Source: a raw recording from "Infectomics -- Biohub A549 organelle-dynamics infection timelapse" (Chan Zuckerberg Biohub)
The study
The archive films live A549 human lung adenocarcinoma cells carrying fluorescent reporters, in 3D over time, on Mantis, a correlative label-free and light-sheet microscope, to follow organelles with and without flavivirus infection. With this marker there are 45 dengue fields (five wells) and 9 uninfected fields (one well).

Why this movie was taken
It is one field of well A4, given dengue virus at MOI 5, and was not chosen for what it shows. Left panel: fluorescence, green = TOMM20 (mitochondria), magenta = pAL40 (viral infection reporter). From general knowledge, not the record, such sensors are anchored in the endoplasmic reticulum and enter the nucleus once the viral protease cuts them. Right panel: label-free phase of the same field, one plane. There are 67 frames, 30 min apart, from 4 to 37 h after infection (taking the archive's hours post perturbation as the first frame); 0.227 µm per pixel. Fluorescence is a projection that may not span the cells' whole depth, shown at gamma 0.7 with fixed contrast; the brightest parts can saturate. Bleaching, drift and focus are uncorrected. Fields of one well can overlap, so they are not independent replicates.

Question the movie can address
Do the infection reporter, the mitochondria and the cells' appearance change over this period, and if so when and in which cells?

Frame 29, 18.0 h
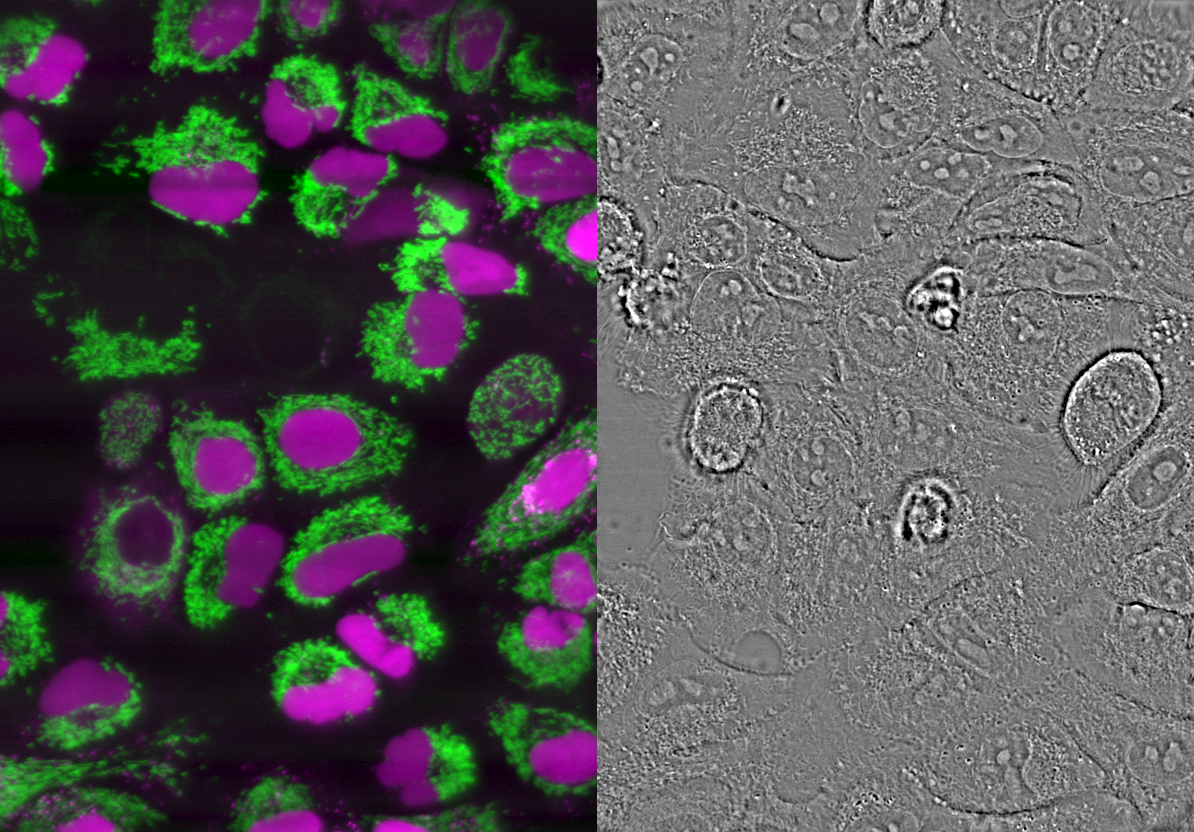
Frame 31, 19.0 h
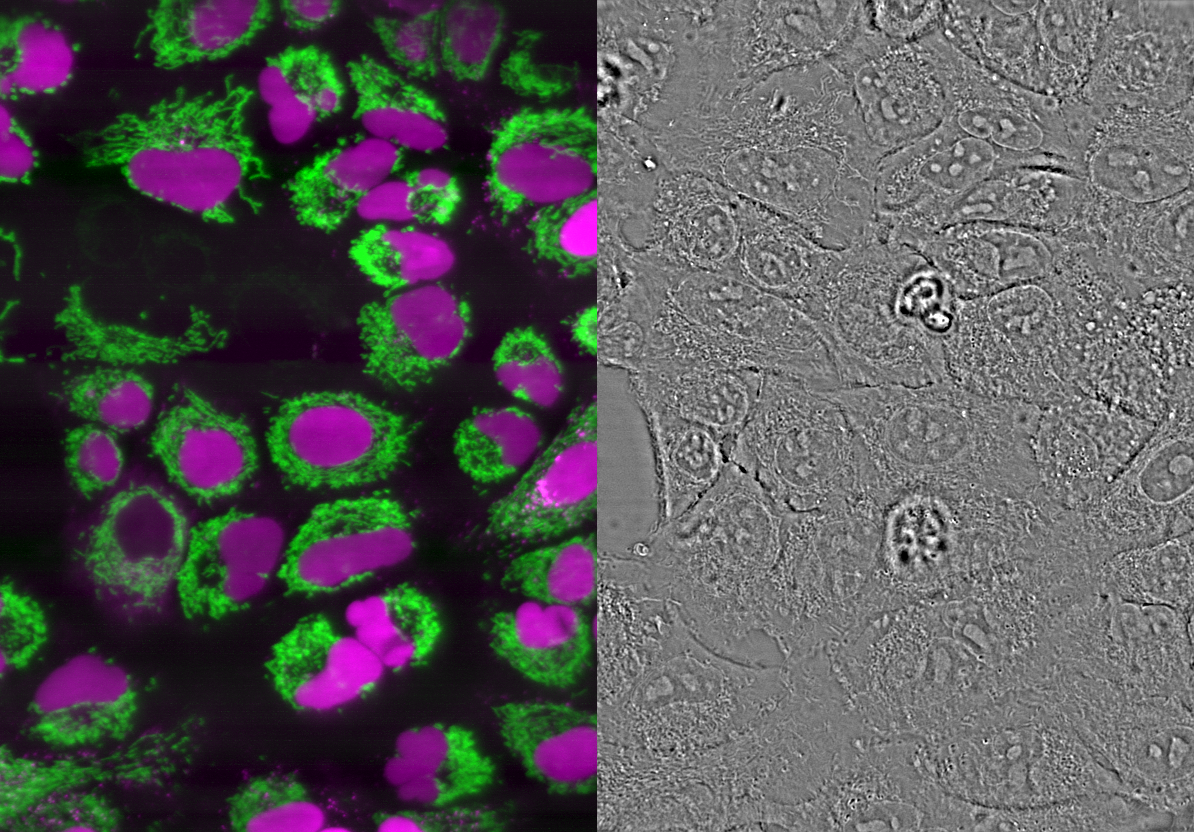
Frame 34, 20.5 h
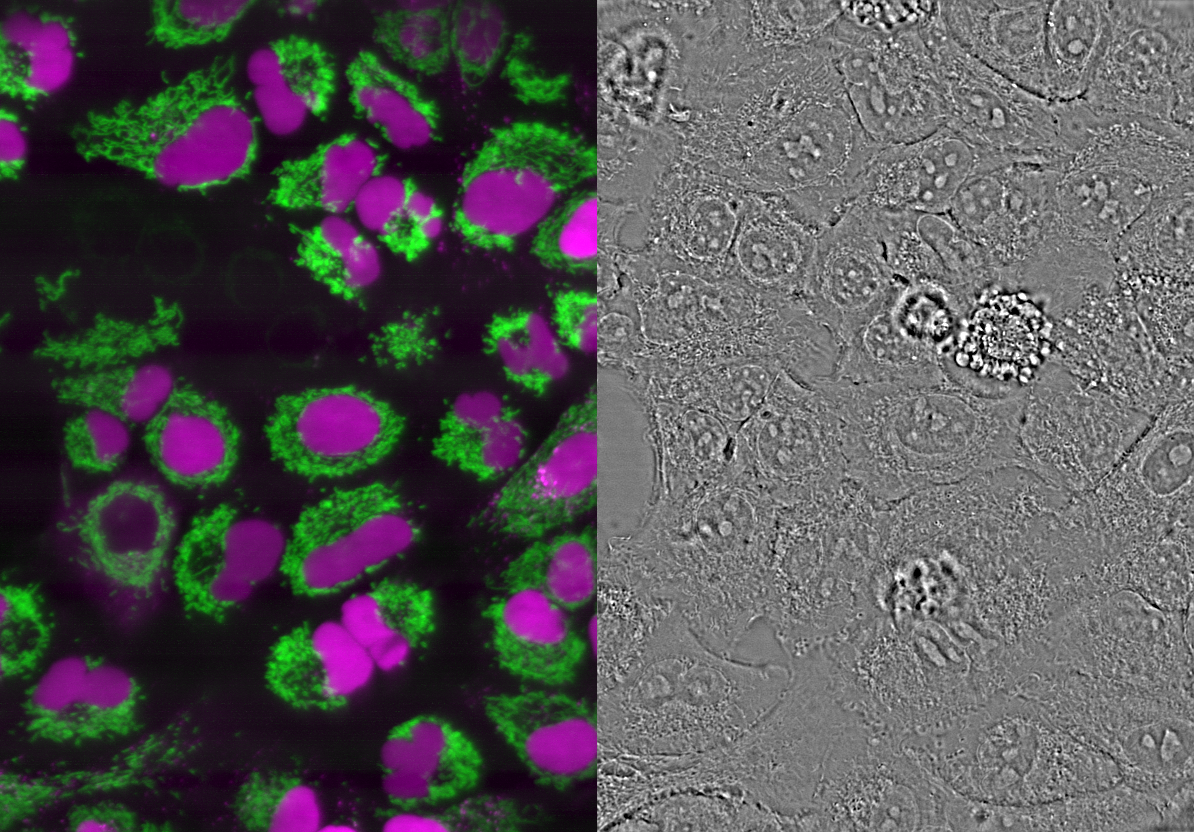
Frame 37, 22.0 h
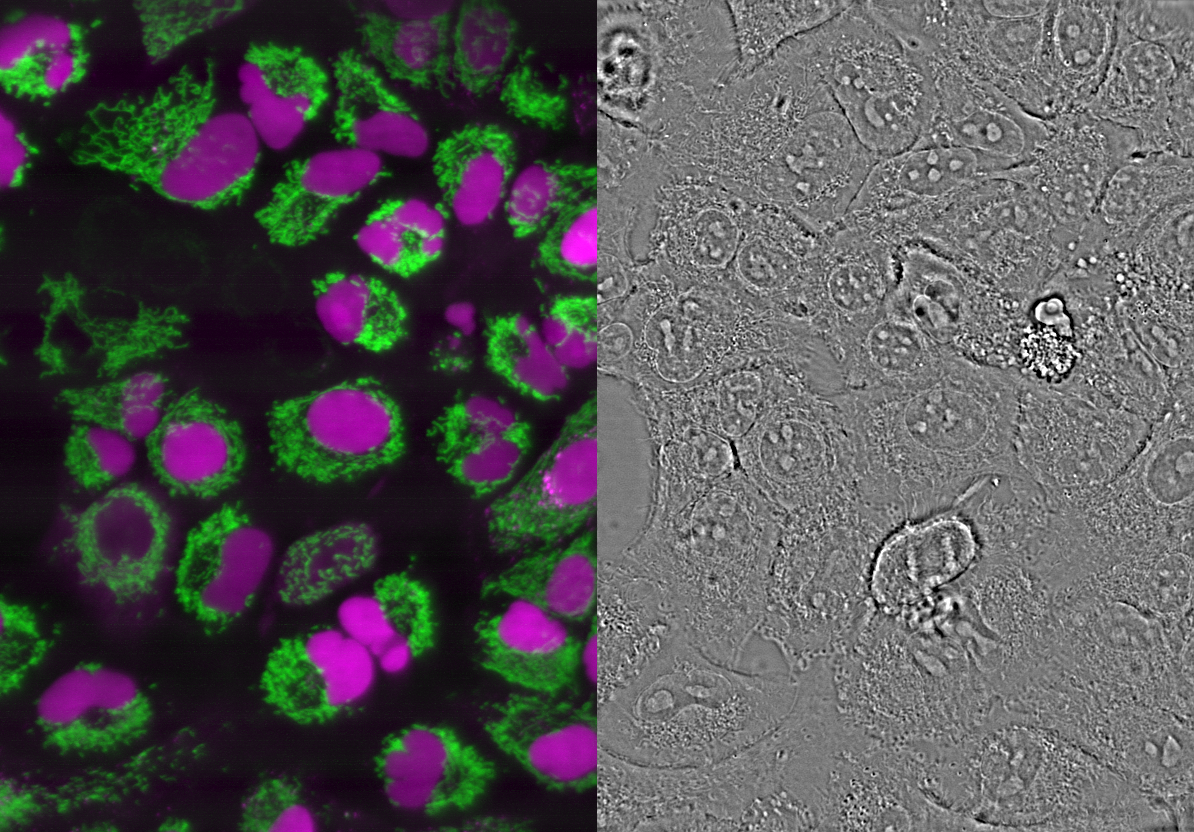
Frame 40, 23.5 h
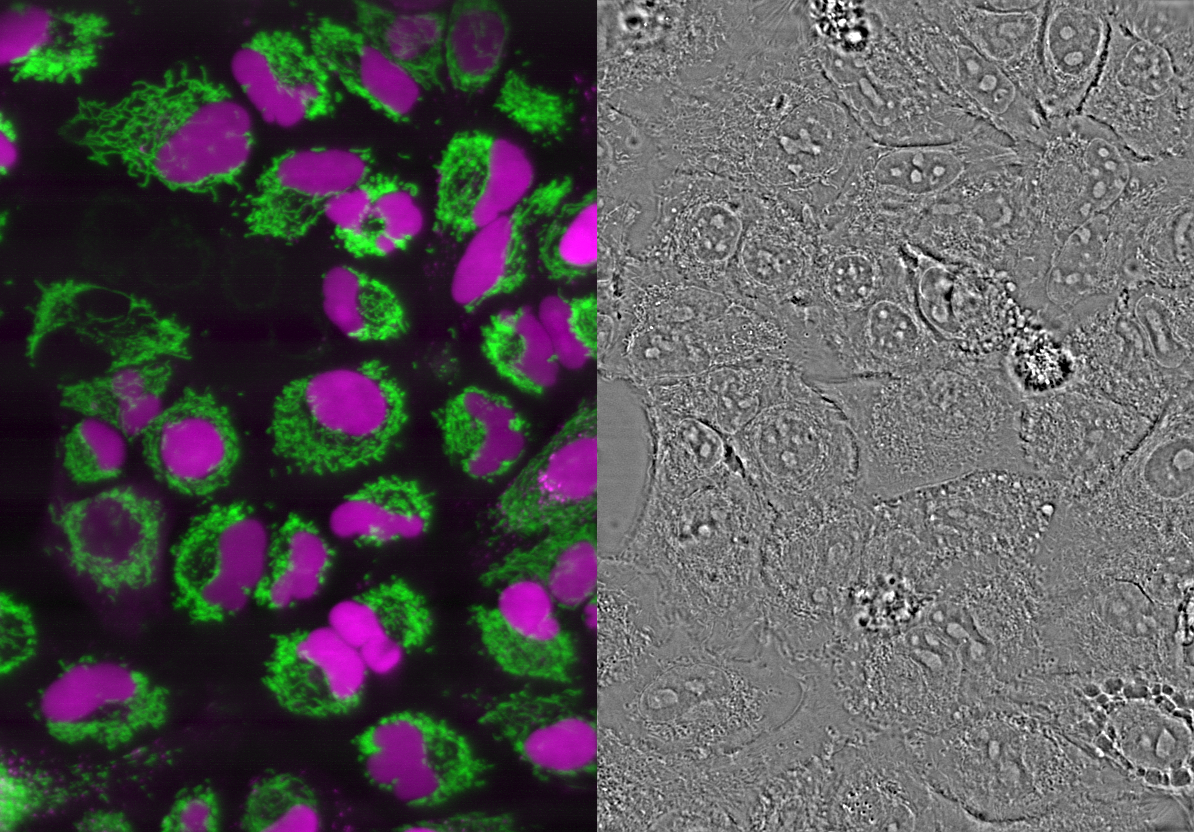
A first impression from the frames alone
Interphase nuclei spill and regain reporter, and both such cells are lobed daughters born after filling. Frames: at 18.0 h the lower daughter's pAL40 spreads through the cell and its mitochondria clump; by 19.0 h the signal is confined to the nucleus again. The same cell repeats this at 25.0 h. The upper right daughter is hazy at 26.5 h, partly refilled at 27.0 h and sharply filled by 28.5 h. Tracked back, both cells come from divisions of filled mothers, and both have a mitochondrial mass pressed between nuclear lobes. Established knowledge: envelope ruptures reseal through ESCRT-III and soluble NLS cargo is re-imported. Inference: dengue-infected cells may have a fragile envelope that fails repeatedly where the centrosomal region presses in. Mitochondrial clumping with each spill suggests a contraction of the whole cell, either as cause or consequence. The phase image shows no mitotic sphere or daughters here. Brief rounding out of focus remains possible.

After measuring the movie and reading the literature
Two infected cells' nuclei leak and refill twice
In one dengue-infected field, two non-dividing cells with lobed nuclei each spill their nuclear fluorescent reporter into the cell body twice and take it back within about half an hour to two hours, as expected if the nuclear envelope tears and reseals; whether infection plays any part is untested.

What cannot be tested here comes first: no envelope or repair marker was imaged, and uninfected cells keep their reporter anchored, so neither the membrane hole nor any role of dengue can be shown from these files.

What is seen is clear. Once the viral protease frees this reporter it sits in the nucleus and reveals any opening. Two non-dividing cells in this field lose it to the cell body and regain it, each twice (4 events, 2 cells).

The first cell, born from a filled mother at about 14.5 h, is soon lobed around a mitochondrial mass. At 18.0 h its reporter floods a flat, angular cell body; it is confined again by 19.0 h. The nucleus/cytoplasm ratio falls from 15.5 to 2.1 and summed signal by 11%. At 25.0 h the ratio falls from 11.6 to 1.7 and is 8.9 half an hour later; the sum dips 19% and returns.

The second cell, a daughter of the 18.0 h mitosis, spills at 26.5 h and refills over about 1.5 h. It also spilled partially at 23.0 h, which the first reader missed. Here the cytoplasmic rise is visual only: my cytoplasm measure did not rise, the sum did not return, and the field dimmed and shifted at 26.5-27 h.

Mitosis is a poor rival: phase shows nucleoli and nuclear outline in a flat cell at 18.0 h, and no sphere in either cell. A projection that misses part of the cell could explain the 11-19% dips, but hardly a diffuse fill of the whole cell outline while neighbours stay filled. Half-hour sampling could hide events and blurs their duration. Mitochondrial clumping is not a rule: one of four events tightened.

Rupture and repair is therefore very likely in these two cells. The dengue link is weak: I found no clear case in 4 other dengue fields holding over three times as many filled-object-frames, though judged by eye and with 21 B4 and one B3 candidates unseen. B4 and B3 include strongly lobed nuclei that did not visibly spill. Lobing and recent birth are shared by both cells, but no rates were measured.

The nearest paper I opened, PMC8657813, reads rupture by the same NLS leakage in uninfected HT1080 cells and shows ESCRT-dependent repair. PMC8699624 describes a Zika compartment that dents the nucleus, and a similar, slower dengue one. What is left as new is the setting, not the process. The decisive test is a constitutive NLS reporter in infected and uninfected A549 cells with a repair marker.

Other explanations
(1) Mitosis or rounding out of focus, <3%. For: mitoses here also release reporter. Against: flat cell, intact nucleoli at frame 29, no sphere or daughters, same lobed cell returns.
(2) Focus, height or projection change, about 3%. For: projection may not span the cell; sums dip 11-19%; field dims and shifts near frame 46. Against: diffuse signal appears across the cell outline while neighbours stay filled, and cytoplasm rises measurably in cell 1.
(3) Transient import failure or leaky pores, about 4%. For: NS2B3 cleaves nucleoporins (PMC7354628, abstract only). Against: sudden, near-complete and reversible in single cells.
(4) Rupture unrelated to infection, in misshapen cancer-cell nuclei, about 75% given rupture. For: known in uninfected cells; only 2 cells of 1 field. Against: no direct test, as no uninfected cell carries a nuclear reporter.
(5) Rupture promoted by a viral compartment or infection-weakened envelope, about 15%; phototoxicity or other stress, about 10%. For: Zika viroplasm dents nuclei (PMC8699624). Against: 0 of 4 other dengue fields, including lobed nuclei in B4 and B3 that did not visibly spill.
(6) Faulty envelope reformation after the preceding mitosis: compatible with (4) or (5); n=2 cells.

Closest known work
Nearest opened: PMC8657813 (passages only). mCherry-NLS time-lapse in HT1080 cells; cytoplasmic accumulation indicates envelope rupture, followed by ESCRT-dependent repair. Same readout and phenomenon; differs in that cells are uninfected and the reporter constitutive. What is left as new is only the setting: 4 such events, twice each in 2 dengue-exposed A549 cells with a protease-released reporter. It cites Vargas 2012 (transient rupture in cancer cells) and Takaki 2017 (actomyosin and nuclear dysmorphia), which I did not open.
PMC8699624 (opened, a check, passages): Zika, and DENV-2 more slowly, form a toroidal viroplasm by the centrosome; in Zika the nucleus becomes bean-shaped. Similar indentation; no rupture in the passages read.
PMC9640912 (opened, a check, passages): ER-anchored NLS reporter released by dengue protease. Same sensor principle; no rupture in the passages returned.
PMC7354628 (not opened, abstract): dengue/Zika NS2B3 cleaves nucleoporins; not transient leakage.
PMC8725468 (not opened, abstract): envelope rupture and reforming in TGF-beta nuclear deformation.
PMC8928808 (not opened, abstract): curvature dilutes lamin B and favours rupture.
PMC13506004 (not opened, abstract): nuclear DNA expelled after viral entry; different event.
My eight searches, on titles and abstracts, returned no paper on repeated interphase rupture in dengue-infected cells.

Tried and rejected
- A first haze detector ranked the known spills low (35, 49 and 52). A second, also requiring a nuclear dip, gave the three known spills ranks 11, 12 and 15, and the frame-39 spill rank 32.
- Candidate strips judged by eye, unblinded: all in main, A3, B2 and A2, 48 of 69 in B4, 44 of 45 in B3. Most were mitoses, dying cells or passing neighbours. Small, partial, or pre-10.5 h spills could be missed, so 0 of 4 is not proof of absence.
- First-event totals at frames 30-31 rejected for neighbour masking.
- 'Dengue-specific lobing' is untested: in one B4 cell lobes precede strong filling, indented or bilobed outlines occur uninfected, and the solidity measure in A2 is invalid because bright objects there are largely ER.
- Mitochondrial contraction with each spill not upheld; one of four events tightened.
- Not done: systematic tracking of every filled daughter, so no rate for lobed against smooth, or daughter against undivided, cells.

